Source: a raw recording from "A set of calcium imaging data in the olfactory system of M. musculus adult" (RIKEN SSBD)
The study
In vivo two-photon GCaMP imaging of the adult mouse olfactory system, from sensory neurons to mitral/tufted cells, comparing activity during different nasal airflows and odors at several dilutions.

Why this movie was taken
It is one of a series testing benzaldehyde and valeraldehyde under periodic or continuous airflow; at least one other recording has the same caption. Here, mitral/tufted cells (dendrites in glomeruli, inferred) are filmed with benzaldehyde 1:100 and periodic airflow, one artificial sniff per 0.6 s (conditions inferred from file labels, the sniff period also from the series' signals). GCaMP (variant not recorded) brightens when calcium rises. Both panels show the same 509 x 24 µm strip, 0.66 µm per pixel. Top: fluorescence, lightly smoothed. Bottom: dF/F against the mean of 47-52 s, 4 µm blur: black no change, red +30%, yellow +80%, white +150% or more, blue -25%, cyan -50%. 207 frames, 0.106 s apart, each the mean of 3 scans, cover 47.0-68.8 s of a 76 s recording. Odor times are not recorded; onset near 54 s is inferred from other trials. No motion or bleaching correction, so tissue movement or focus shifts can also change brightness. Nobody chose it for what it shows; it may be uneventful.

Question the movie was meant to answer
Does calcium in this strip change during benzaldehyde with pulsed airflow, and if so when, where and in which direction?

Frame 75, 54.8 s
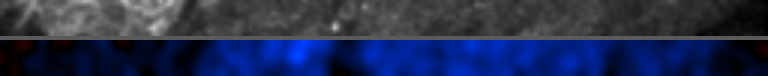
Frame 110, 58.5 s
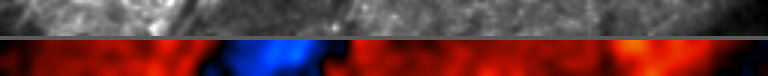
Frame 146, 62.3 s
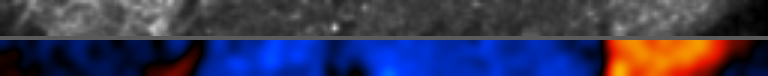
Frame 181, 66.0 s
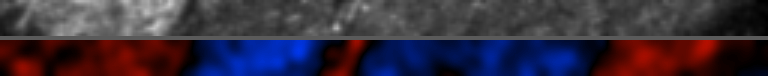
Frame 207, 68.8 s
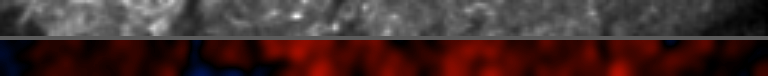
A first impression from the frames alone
One glomerulus bursts as odor input to the others apparently ends. The far territory's calcium jumps to almost 90% above its mean at 61.0-61.1 s, nearly twice its preceding 45-48% peaks. At the same moment the neighbour and brightest territory collapse. It then decays over about 5 s. The edge toward the neighbour is sharp and the changes on either side are opposite, so tissue movement or a brightness change explains this poorly. The notes say a second benzaldehyde trial repeats it and two valeraldehyde trials do not. Possible causes are receptors sensitive to falling concentration, release from depolarization block or receptor saturation, or release from lateral inhibition by the neighbour. The movie cannot separate these.

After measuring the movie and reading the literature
One glomerulus flares when the odor stops
In the smell centre of a living mouse, one odor-input unit gave an extra-large, prolonged calcium pulse just as its neighbours fell silent at the apparent end of benzaldehyde, in both of two pulsed-air trials, but not in the one continuous-air benzaldehyde trial or in either of two valeraldehyde trials.

The cause is untested: the set has no valve record, blank switch, drug or sensory-axon imaging, and one of the three benzaldehyde trials lacks the overshoot. What is seen is clear. With pulsed air and benzaldehyde, the left territory and large neighbour B brighten with each pulse, one dim territory is suppressed, and the far glomerulus brightens late. When odor apparently ends, B and the left territory fall while the far glomerulus gives its largest pulse since onset: 0.93 dF/F at 61.1 s against 0.51 +/- 0.05 for the preceding five peaks. Its whole-cycle mean doubles, from 0.35 to 0.73, so the 3-scan averaging did not make it. It reverses sign at the border with B, movement is below 0.2 µm and nothing there is clipped.

The overshoot occurs in 2 of 2 pulsed-air benzaldehyde trials, 0 of 1 in continuous air and 0 of 2 with valeraldehyde. All concern one glomerulus in apparently one animal.

The set narrows the first reader's three causes. Far lags B by 0.26-0.28 s, nearly half a sniff, in 3 of 3 benzaldehyde trials and by 0.03 s in 2 of 2 valeraldehyde trials. B is a poor candidate for sole inhibitor: in continuous air B is near baseline yet the lag persists, and with valeraldehyde B pulses while far is in phase. Far starts about one frame after B with benzaldehyde and before it with valeraldehyde, which argues, weakly at this sampling, against strongly driven input falling into depolarization block.

On a clock fitted to B, far leaves its usual cycle upward 0.30-0.35 s after the last pulse in 3 of 3 benzaldehyde trials. The simplest inference is that each pulse brings a suppression that cuts the response short, and at odor end this is missing. Two measurements go against it: the first benzaldehyde pulse produces no dip but the largest response of the trial, and in continuous air the excess is small and the cycle mean falls. A delayed or lingering odorant, or an added response to the clean-air sniff, remains possible.

Offset responses in glomeruli are published: mitral/tufted glomeruli with anticorrelated post-odor activity and rebound after suppression in PMC13066794, and 2% of glomerular regions in PMC3578271. The source paper could not be read. This is a new case of a known kind. What I did not find in print is one glomerulus being late with an offset burst for one odor and in phase without it for another.

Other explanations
1. Release from lateral inhibition by adjacent B alone (about 8%, inside the 45%). For: opposite signs across the border, antiphase with B, benzaldehyde pulses of B (amplitude 0.39-0.41) larger than its valeraldehyde pulses (0.27). Against: in continuous air B's mean is -0.02 and its pulses 0.12, yet far is still 0.28 s late; with valeraldehyde B pulses while far is in phase and has no burst. A or glomeruli outside the strip remain possible.

2. Depolarization block or saturation (15%). For: onset transient larger than later peaks, recovery between pulses, burst as drive falls, no dip at the first pulse. Against: strong drive should start early, but far starts 0.105-0.138 s after B in 3 of 3 benzaldehyde trials (about one frame, so coarse); valeraldehyde drives it harder with no rebound in 2 of 2.

3. Lingering, delayed or falling odor at a sensitive receptor (25%). For: late start, lag, and a tail decaying over 2-3 s that pulses with sniffs. Against: alone it does not make the first post-odor cycle twice the steady one, and continuous air gives no overshoot.

4. Pure response to the valve or to clean air (5-10%). Absent at the end of 2 of 2 valeraldehyde trials; no blank control.

5. Motion, focus, clipping, bleed-through or frame averaging (<2%): checks.

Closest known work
Nearest, PMC13066794 (opened, passages): two-photon GCaMP6f of mitral/tufted dendrites in glomeruli; distinct, anticorrelated ON and OFF sets; rebound excitation of glomeruli after suppression. Left as new: one glomerulus that is ON, half a cycle late, and then OFF for one odor and in phase without OFF for another; different odors in mice.

PMC3578271 (opened): in vivo mouse bulb; OFF responses in 3% of juxtaglomerular cells and 2% of 91 glomerular regions, tested with several durations; rebound firing after inhibition. Same: calcium rise at odor end. Differs: no sniff-cycle resolution, OFF classed apart from ON.

PMC6397952 (opened): some mitral/tufted cells respond to concentration decrements between sniffs; recorded as spikes.

PMC3610170 (opened): apparent offset responses in awake mice from sniff bursts; a confound that artificial airflow (inferred here) should remove.

PMC8059884 (opened): glutamate input to mitral/tufted dendrites differs by odor in one glomerulus, including increases outlasting offset; supports an input-side contribution.

PMC11908152 (opened): excitation and suppression of mitral/tufted glomeruli, benzaldehyde included; no offset burst in passages read.

PMC6597857 (opened): inhalation-linked suppression. PMC8127944 (opened): excludes offset dynamics. PMC6367436, PMC7335155: abstracts only.

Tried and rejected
Tissue movement (registration). Clipping. Spread from the neighbour (column profile). An ordinary late peak (8-9 peak-sd, wider). Frame averaging: each frame is a mean of 3 scans (0.106 s, about 5.6 frames per sniff), which can shave peaks by varying amounts, so whole-cycle means were compared; they double in 58 and rise by about 60% in 59. It limits onset differences to about one frame. The colour blur and fixed scale could not create the effect, since the gray panel agrees. The clip is an excerpt (47.0-68.8 s of 76 s), so late recovery is cut off. Neighbour B as sole inhibitor: disfavoured. My first departure estimate for 59 (about 0.2 s) came from frame-quantised peak picking; the fitted clock gives 0.30 s. Exponential fits to valeraldehyde tails were meaningless, and the a check offset z-scores for valeraldehyde fall on a decaying flank, so are not used. Registration in a check crashed and was redone in a check. Valeraldehyde far peaks sit near the display ceiling; sizes are lower bounds.

